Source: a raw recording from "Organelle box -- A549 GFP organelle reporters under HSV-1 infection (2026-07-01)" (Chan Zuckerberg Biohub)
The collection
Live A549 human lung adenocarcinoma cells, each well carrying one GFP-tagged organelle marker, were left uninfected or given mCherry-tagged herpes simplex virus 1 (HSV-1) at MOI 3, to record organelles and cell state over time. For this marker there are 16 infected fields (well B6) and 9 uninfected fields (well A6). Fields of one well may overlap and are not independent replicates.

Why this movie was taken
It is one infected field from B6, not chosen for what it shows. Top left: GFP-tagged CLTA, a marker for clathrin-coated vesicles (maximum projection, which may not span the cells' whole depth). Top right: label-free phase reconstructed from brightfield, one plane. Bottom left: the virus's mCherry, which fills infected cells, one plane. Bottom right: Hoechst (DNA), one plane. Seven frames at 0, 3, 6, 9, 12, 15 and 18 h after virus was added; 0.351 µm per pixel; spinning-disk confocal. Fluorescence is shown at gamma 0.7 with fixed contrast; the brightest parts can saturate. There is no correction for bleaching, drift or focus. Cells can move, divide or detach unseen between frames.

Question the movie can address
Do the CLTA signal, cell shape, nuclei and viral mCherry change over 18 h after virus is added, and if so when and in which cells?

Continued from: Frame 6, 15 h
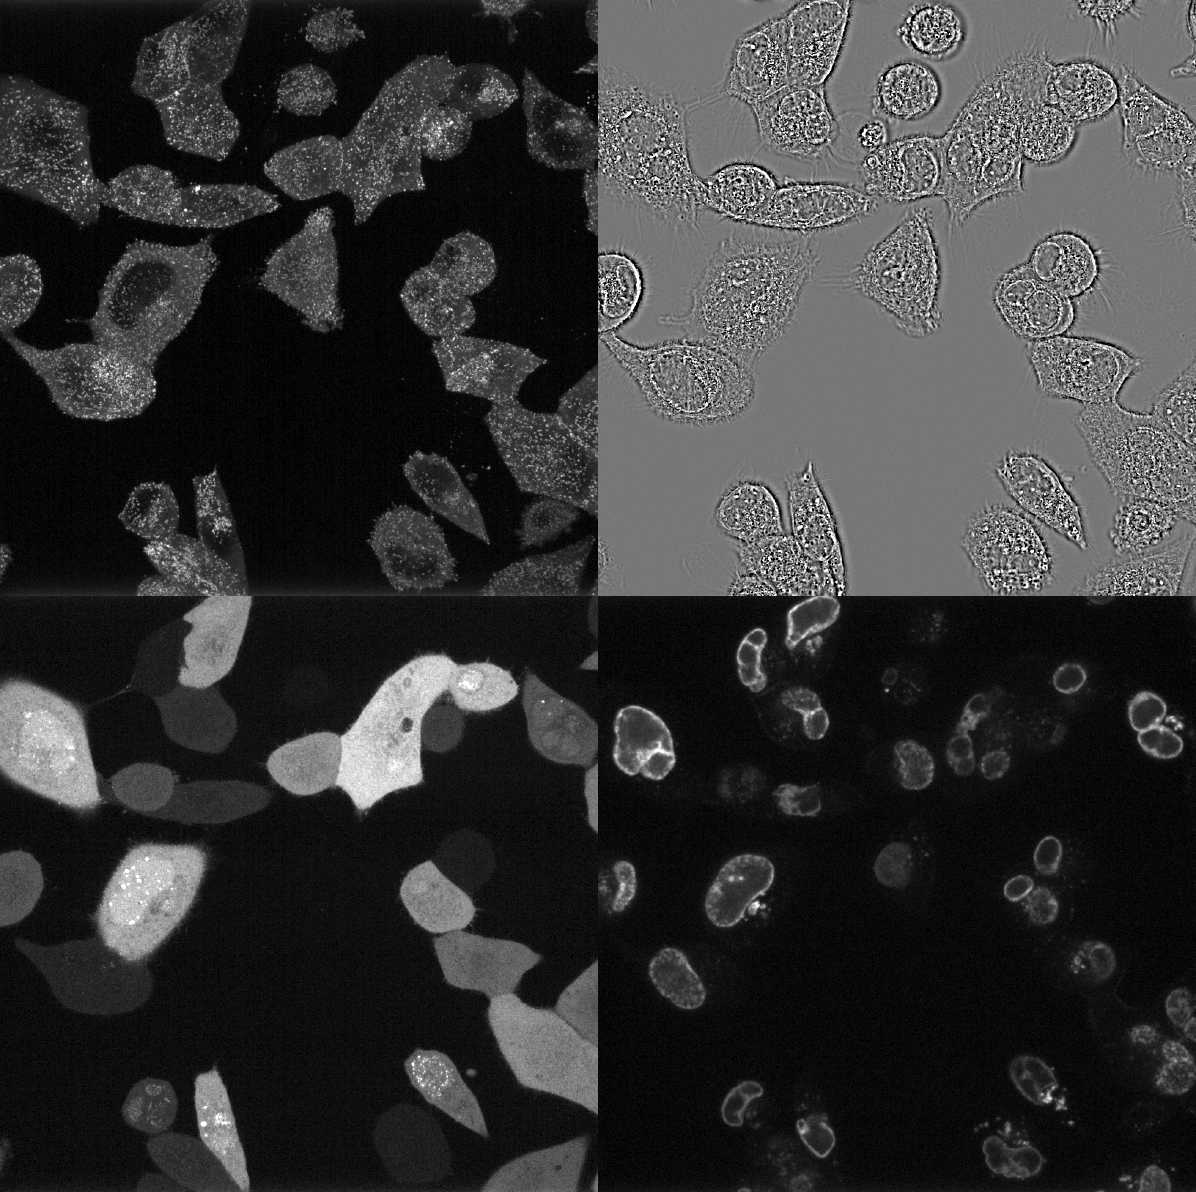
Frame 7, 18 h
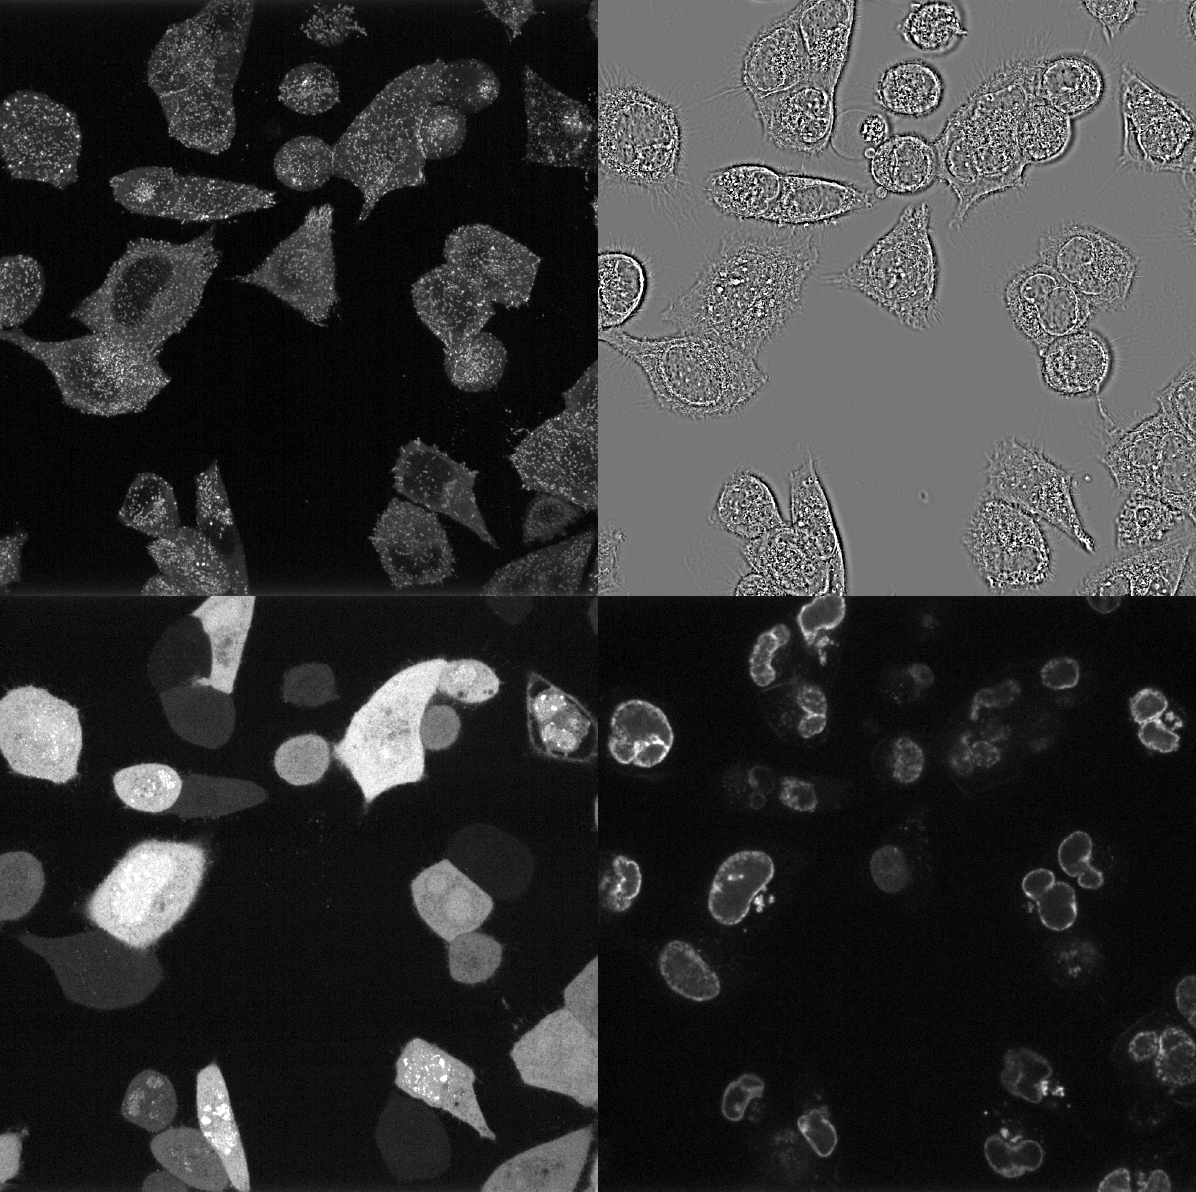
Infection continues to advance cell by cell, with nuclear accumulation of viral protein now evident in more cells. The compact cell left of the still-faint elongated one turns from weak to bright with nuclear foci, and foci enlarge in the lower-right spindle cell as it spreads. In the cell left of the central one the nucleus becomes intensely labelled; part of it saturates, so whether its earlier foci have merged cannot be told.

The most distinctive change is in the cell at the upper-right edge. mCherry roughly doubles in its two nuclei and their foci, while the peripheral cytoplasm goes dark inside a thin labelled margin and phase shows a dense core drawn in from the edge. Its diffuse CLTA haze falls by about half in the same interval, yet CLTA puncta and a juxtanuclear cluster remain. Loss of soluble protein through a damaged membrane, or thinning of the peripheral cytoplasm, would fit both markers, with viral protein retained or imported in the nuclei. Heavy infection need not abolish clathrin organisation.

Adhesion remains dynamic: the upper-left bright cell and two other positives round up, while a weakly positive right-hand cell spreads. The central cell re-extends its left process, remains mCherry-negative and keeps an even but dim nucleus and no CLTA cluster; it may have escaped productive infection, though silent infection is possible.

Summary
HSV-1 brings its genome into the host nucleus, makes viral proteins and, in other work, replicates its DNA there while pushing host chromatin to the rim (PMC6832731). Clathrin meanwhile continues to form coats at the plasma membrane and internal membranes. At 0 h the A549 cells form a spread, incomplete sheet with CLTA puncta and juxtanuclear clusters. Some margins retract by 3 h, and contraction is widespread by 6 h, when mCherry is only just detectable in about four cells. By 9 h many cells express the reporter, several have dark nuclear interiors with Hoechst-rich rims, and the bright upper-left cell already concentrates mCherry in its nucleus. From 12 to 18 h, mCherry rises unevenly, some nuclei enlarge by half or more, and nuclear foci of probable viral protein grow and spread to more cells. Cells contract and re-spread repeatedly, so rounding is not simply death. CLTA puncta persist even in heavily expressing cells, while juxtanuclear clusters become less distinct in many. One central cell stays mCherry-negative without a chromatin rim, though it too loses its CLTA cluster by 15 h.

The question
Yes for virus, nuclei and shape; partly for CLTA. Viral mCherry is barely detectable at 6 h, widespread by 9 h, then bright and increasingly nuclear in some cells by 18 h; three uninfected fields show none. Nuclear rims appear at 9 h in several positive cells and are common by 15 h, and were not seen in uninfected nuclei. Cell cover falls from about 71% to 49% by 6 h and 39% by 9 h, as in two other infected fields, whereas uninfected sheets keep dividing and spread to 90–99%; so the contraction goes with infection from 6 h, before most reporter signal. The 3 h retraction in right-hand cells was not matched in the other two infected fields and stays unassigned. Mean CLTA per cell area falls about 15%, little different from the 7–13% fall without virus, so general dimming is not evidence of infection. Distinct juxtanuclear clusters do differ: they drop from about 25 to 8 here and fall by half or more in the other infected fields, but hold or increase without virus. Rounding and focus may contribute, so dispersal of the clathrin-bearing membranes is probable, not proven. All infected fields come from one well, as do all uninfected ones.

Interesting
Nuclear remodelling can run ahead of reporter strength. The lower-left cell and the lower cell of the lower-right pair stay faint to 18 h, roughly a tenth of the brightest cell or less, yet have rimmed nuclei, perhaps because viral DNA replicates while the tagged protein lags. Moderately sure; image ICP8 or labelled viral DNA with mCherry, with and without a viral polymerase inhibitor.

The upper-right edge cell loses peripheral cytoplasmic mCherry between 15 and 18 h while its nuclear signal doubles and its diffuse CLTA halves around persisting puncta. Two unrelated proteins thinning together favours leakage of soluble protein or retreat of the cytoplasm over simple nuclear import of the viral protein alone. I am sure of the redistribution but not its cause; use frequent imaging with a membrane-impermeant dye and photobleaching.

The central cell remains negative despite early contact with a neighbour that becomes intensely positive. At a true MOI of 3, about 5% of cells would escape initial infection by chance, so resistance is unnecessary; but in other work many exposed cells are abortively infected (PMC6570482), and its lost CLTA cluster and shrinking, dimming nucleus show that it is not a clean uninfected reference. Low confidence; stain for ICP4 and viral genomes, and image longer for spread.

